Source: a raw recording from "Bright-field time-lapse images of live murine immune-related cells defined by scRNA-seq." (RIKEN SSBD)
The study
Single live mouse cells were filmed without labels (Nikon Ti2-E, 20x objective), then isolated by an automated cell picker and profiled by single-cell RNA sequencing, which gave each cell its type. One set covers three cell lines (T cell, leukemia, hematopoietic progenitor); the other, which includes this movie, covers primary peripheral blood mononuclear cells (CD4+ T, CD8+ T and B cells).

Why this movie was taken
It is one of many recordings that pair a cell's appearance over time with its sequenced type; it was not chosen for any event. It shows one primary CD8+ T cell. Greyscale is transmitted light in one focal plane; brightness is optical contrast and depends on focus, not a reporter. 30 frames, 1 min apart, 0 to 29 min. The field is 32 x 32 µm, enlarged 4x (bicubic) from 100 x 100 pixels, so finer detail is interpolated; 0.08 µm per pixel as shown. Contrast is fixed; no frames were dropped or averaged. The crop appears re-centred on the cell in each frame (inferred), so travel across the dish cannot be read. No treatment or stimulus is recorded; medium, temperature and substrate are unknown.

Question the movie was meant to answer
What do the shape, size, outline and internal texture of this cell look like over 29 min, and do they change?

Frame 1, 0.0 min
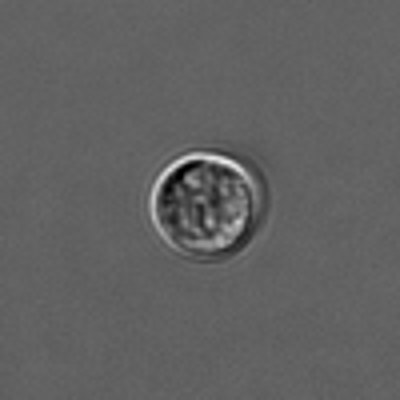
This is a single mouse CD8+ T cell, a circulating lymphocyte whose job is to inspect other cells for foreign peptide on MHC class I and, once activated, to kill them. In a resting cell of this type, the nucleus fills most of the volume. A thin shell of cytoplasm around it holds a few mitochondria, the centrosome and the Golgi. Under the membrane, an actin-myosin cortex under tension and a vimentin cage help keep a suspended cell round; chemokine or adhesion signals can break that symmetry into a leading edge and a uropod. No such stimulus is recorded here, so the movie probes what the cell does unprompted.

At the start the cell is unpolarised: its outline is nearly circular, about 8 µm across, with no lamellipodium, uropod or clear bleb. That suggests even cortical tension and little or no spreading. A sphere that size holds about 270 µm³, much nearer to freshly isolated human CD8+ cells (about 190 µm³) than to activated ones (about 860 µm³) (PMC10225623), though this mouse cell's activation history is unknown. The sharp border around most of the cell argues for an intact membrane. A faint shell lies outside one flank; it could be a shallow bulge or only defocus. The coarse mottling inside probably mixes clumped chromatin with overlying organelles, but no nuclear boundary can be resolved. The denser-looking crescent on one flank and paler patches opposite could reflect an off-centre nucleus, although uneven optical shading across the cell could produce the same asymmetry.

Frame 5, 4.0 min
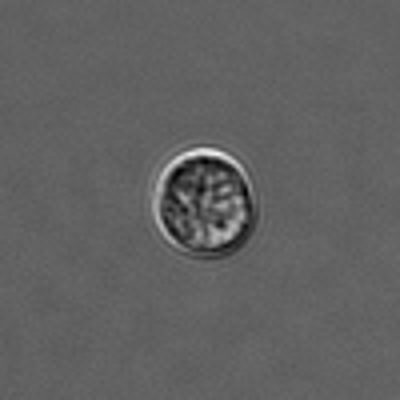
The T cell stays rounded and unpolarised over these four minutes while its contents, or our view of them, change. Its outline departs only slightly from a circle, becoming a little egg-shaped at 1 min and recovering, so the cortex is probably holding fairly even tension with small fluctuations. The faint shell outside one flank at the start is gone by 1 min; it may have been a shallow bulge that retracted, but defocus could also explain it.

The internal mottling is rearranged so thoroughly each minute that I cannot follow any granule or chromatin clump. Organelle movement probably contributes, but whole-cell rolling, nuclear rotation or a small focus change could replace the pattern just as fast. The denser and paler flanks, however, keep roughly the same orientation as this texture changes, which weakens my earlier off-centre nucleus idea and favours optical shading.

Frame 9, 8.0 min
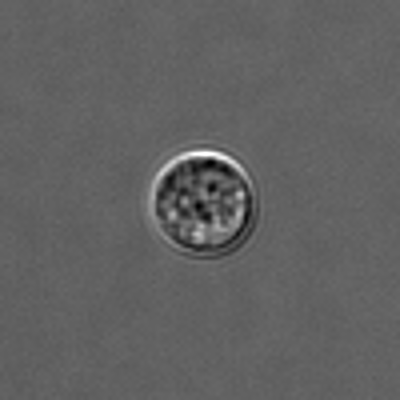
The CD8+ T cell holds its resting, rounded form through 8 min. Its diameter stays near 8 µm and it forms no lasting protrusion, so there is still no sign of spreading, polarisation or swelling. In other work, T cells exposed to chemokine polarise within a few minutes (PMC12457651); this cell probably either lacks such a cue or is not responding to one. A slight shoulder on one flank at 7 min has smoothed out by 8 min. It could be a brief cortical fluctuation, but it is too small to call a bleb.

The interior keeps changing, though not equally fast: part of the central pattern, a pale streak between dark ones, is probably still recognisable from 5 to 6 min and is lost by 7 min. A ring-like feature at 6 min does not persist, and several compact dark spots stand out at 8 min. These could be organelles or chromatin clumps coming into focus, and a single plane cannot show that they are new. The fixed shading favours optics over an off-centre nucleus only if the cell is rolling; if organelles alone are moving, a stationary off-centre nucleus remains possible.

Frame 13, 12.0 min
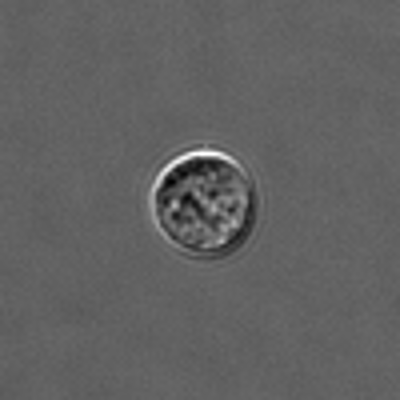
The CD8+ T cell briefly departs from round on its denser-looking flank, then recovers. A slight peak at 9 min becomes a broad, low corner beside a flattened stretch at 10 min, and the outline is nearly circular again by 11 min. Corner and flat differ from a circle by only a few tenths of a micrometre and the edge stays continuous, so this probably reflects a local imbalance of actomyosin tension that the cortex soon corrected. It is neither a clear bleb nor the start of polarisation, and a passive tilt of a slightly uneven cell could look similar.

Inside, a dark diagonal bar and a small spot beside it keep their places from 9 to 10 min. The cell therefore probably did not roll far in that minute, even as its outline changed, though the pattern is lost at 11 min. A similar bar at 12 min may be a different structure. The broader dark rim opposite the bulge at 10 and 12 min could be thin peripheral cytoplasm, or just defocus.

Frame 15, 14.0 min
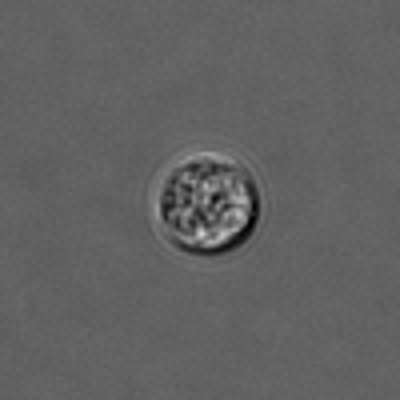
The T cell keeps its round, resting shape through 14 min, with a continuous border and a diameter still near 8 µm. It shows no protrusion or spreading, so the tension imbalance I suggested at 10 min has led to no lasting polarity. A dark spot near the centre stays in roughly the same place from 12 to 13 min while the bar attached to it disappears; that might be organelles shifting around a fairly still nucleus, but I cannot confirm it is one structure.

Between 13 and 14 min the cell's whole optical appearance inverts. The bright rim fades on one flank, the opposite rim becomes a broad dark crescent, and the interior turns from darker than the medium to about as bright, in a finer mesh. Chromatin and organelles are unlikely to reorganise so uniformly in a minute. A B cell recorded on the same plate inverts between the same two minutes, so a focus shift common to both is likelier than anything this T cell did. The outline's slight apparent narrowing comes with that shift and is not evidence of shrinkage. The diffuse shell now lies on the opposite side from the one at the start, so it does not settle what that was, and the dark rim is less convincing as peripheral cytoplasm.

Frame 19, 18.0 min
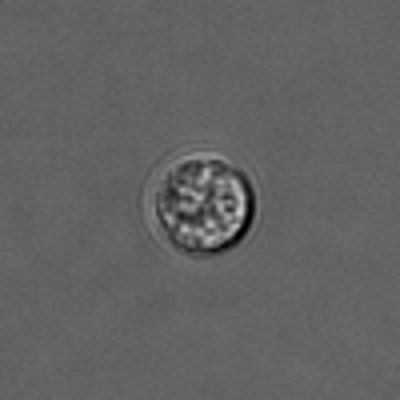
The CD8+ T cell is still resting in form, but its interior keeps rearranging beneath a steady outline. It remains about 8 µm across and close to circular through 18 min, with no protrusion or spreading. The cortex is therefore probably still balancing tension evenly, and the bulge at 10 min looks like an isolated fluctuation.

From 14 to 15 min a central dark spot keeps its place while most of the mesh around it is replaced; if it is one structure, the cell probably did not roll far in that minute and organelles moved past it. The spot is lost by 16 min, and a dark bar at 17 min does not persist to 18 min. The faded rim and dark opposite crescent that appeared at 14 min stay throughout, so the texture is turning over within a nearly constant focal state, and a focus shift alone is a poor explanation. Organelles moving around the nucleus, nuclear rotation or intermittent rolling could each be responsible; a round cell can roll without changing its outline, and one-minute sampling cannot separate these.

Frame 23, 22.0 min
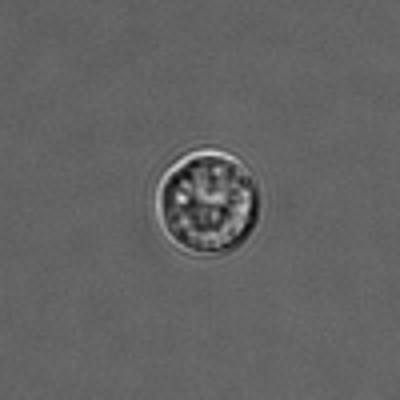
The CD8+ T cell stays rounded and unpolarised through 22 min, with its interior still shifting inside a nearly constant outline. Its diameter remains about 8 µm, with no bleb, spreading or shrinkage, so it shows no visible activation and none of the gross shape changes of apoptosis. A slightly flattened stretch on one flank at 22 min, only about 0.1 µm deep, is the sole distortion; it could be a small cortical fluctuation or a different side of a slightly uneven cell turning into view. Part of the central pattern probably carries over from 19 to 20 min, so the contents or the cell may have paused. Compact dark spots at 20 min then give way to a pale centre partly edged by a dark arc at 21 min, and neither pattern can be matched securely at 22 min. Organelle movement, nuclear rotation and rolling therefore all remain possible.

At 22 min a smooth, bright rim replaces the diffuse shell along the flattened flank while the opposite dark rim thins, partly reversing the 14 min change. This could be organelle-free cytoplasm under the membrane, but the coordinated change fits a shift in cell height or focus better. The B cell on the same plate does not switch back at this minute, which leans towards a height change of this cell; if so, it is probably only loosely attached. The slight apparent widening includes this rim, so it is not evidence of swelling.

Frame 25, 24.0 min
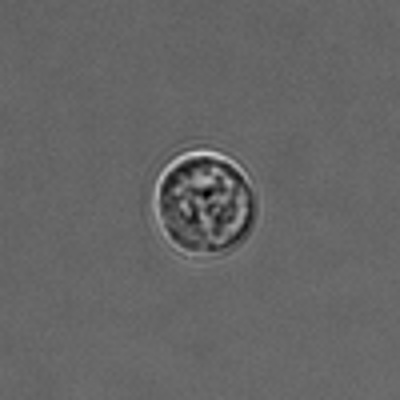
The CD8+ T cell stays rounded and quiescent-looking through 24 min, its cortex probably still resisting lasting deformation. The slightly flattened stretch on the bright-rimmed flank at 22 min has nearly rounded out by 23 min. The diameter remains near 8 µm, and no protrusion or bleb forms.

Inside, the texture softens at 23 min, then sharpens at 24 min into a compact dark spot near the centre with pale branching strands below it. The spot could be condensed chromatin or overlapping organelles, but one plane cannot show that it is newly formed. The bright rim persists throughout, so a focus shift alone is unlikely to explain the whole rearrangement, though it may explain the softening. A pale granule near that flank may have shifted about 1 µm from 22 to 23 min, but its identity is too uncertain to separate organelle transport from rolling.

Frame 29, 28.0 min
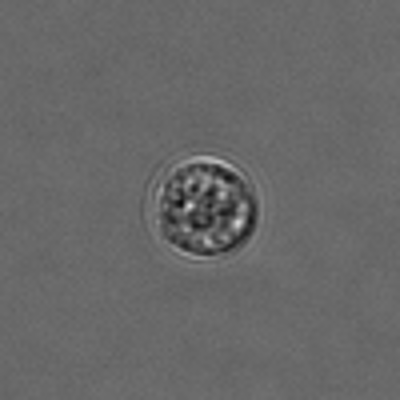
The CD8+ T cell remains round and unpolarised through 28 min, about 8 µm across, so its cortex is probably still balancing tension evenly. A slight oval shape with a low shoulder at 25 min is gone by 26 min. Like the earlier fluctuations, it leads to no protrusion or spreading.

The interior is again remade each minute: a mesh at 25 min, coarser patches at 26 min, then discrete dark and pale granules at 28 min that I cannot trace back. Mitochondria or other organelles around the nucleus could look like this, but so could chromatin clumps, and the granules need not be new.

On the flank opposite the bright rim, a dark crescent lined by a pale arc appears at 25 min, thins at 26 min and returns at 27 min. This reversal favours changes in cell height or focus over moving cytoplasm. By 28 min the bright rim has broken into a diffuse shell along one side, further weakening my 22 min suggestion of organelle-free cytoplasm.

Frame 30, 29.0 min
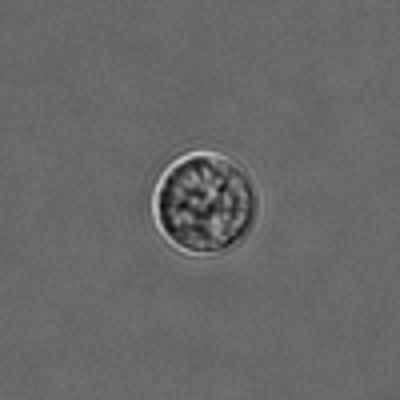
The CD8+ T cell ends the recording as it began, round, unpolarised and about 8 µm across with a continuous border. Over 29 min its cortex has let through only small, reversible distortions, as expected of an unstimulated lymphocyte, though shape alone cannot establish its activation state.

The discrete granules of 28 min are replaced by connected, curving dark strands with paler gaps, and I cannot match any of them across the minute. The smooth bright rim also re-forms on the flank that had the diffuse shell, with a dark band inside it, while the opposite dark crescent thins. So rapid a reversal fits a change in cell height or focus, probably combined with rolling or organelle movement, better than chromatin remodelling.

A pale notch now interrupts the dark inner border near one end of the bright rim. It might be a pocket of cytoplasm beside an indented nucleus, but a single frame cannot show that. The outer border stays smooth there, so it is not a bleb.

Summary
A resting CD8+ T cell is mostly nucleus within a thin cytoplasmic shell. Its actin-myosin cortex is known to help keep it round (PMC10225623) until chemokine, adhesion or antigen signals break that symmetry. This cell stayed round and unpolarised from 0 to 29 min, about 8 µm across, with no lasting protrusion, spreading, measurable swelling or gross apoptotic change. Its outline departed only slightly from a circle: a little egg-shaped at 1 min, a low corner at 10 min that was gone by 11 min, a slightly flattened stretch at 22 min, and a shoulder at 25 min gone by 26 min. These were probably small tension imbalances that the cortex corrected, though a slightly uneven cell turning could look similar.

Inside, the texture was largely replaced from one minute to the next, apart from partial holds at 5–6, 9–10, 12–13 and 19–20 min. Organelle movement, nuclear rotation and rolling probably contribute in unknown proportions. The cell's optical appearance passed through three states (0–13, 14–21 and 22–29 min), which report height or focus rather than a change in the cell's contents.

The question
The movie answers this partly. Shape and size are clear within the focal plane: the cell is nearly circular and about 8 µm across throughout, with only brief distortions of a few tenths of a micrometre, clearest at 10 min. The outline is smooth, but its rims vary: strongly bright on one flank to 13 min, faded with a thick dark crescent opposite from 14 to 21 min, then a thinner, fluctuating bright rim. Apparent diameter varies by several tenths of a micrometre with these states, so small size changes cannot be read. The texture clearly changes, from compact dark spots at 8 min to curving strands at 29 min. Whether the contents reorganised or merely turned into view is unresolved, as are volume and nuclear shape.

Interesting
1. The interior is replaced within a minute beneath a steady outline, yet sometimes partly holds its pattern (clearest at 9–10 min). It does so while the rim shading is steady (1–13 and 14–21 min), so focus alone is unlikely to be the cause. Two other CD8+ T cells in the dataset also lose their pattern within a minute or two, whereas an inert-looking one keeps its pattern for 29 min, so the turnover is not camera noise. It could mean intermittent rolling, nuclear rotation or organelle traffic; I am confident of the change, not the cause. Imaging at one-second intervals in 3D with DNA and mitochondrial dyes plus a surface bead would separate them.

2. A low corner at 10 min is gone by 11 min. It could be a local cortical weakness repaired by actomyosin; my confidence is low to moderate, because one frame shows it best and tilting could mimic it. Faster imaging of labelled actin and membrane, with and without myosin II inhibition, would test this.

3. The rim shading inverts at 14 min, partly returns at 22 min and fluctuates from 25 to 29 min. A B cell on the same plate inverts at 14 min too, so that step is probably shared focus; it does not switch back at 22 min, so that step may be this cell changing height. My confidence is moderate for shared focus at 14 min, low for bobbing later. Tracking a fixed bead beside the cell would reveal stage drift, and comparing ICAM-1-coated with non-adhesive surfaces would test attachment.

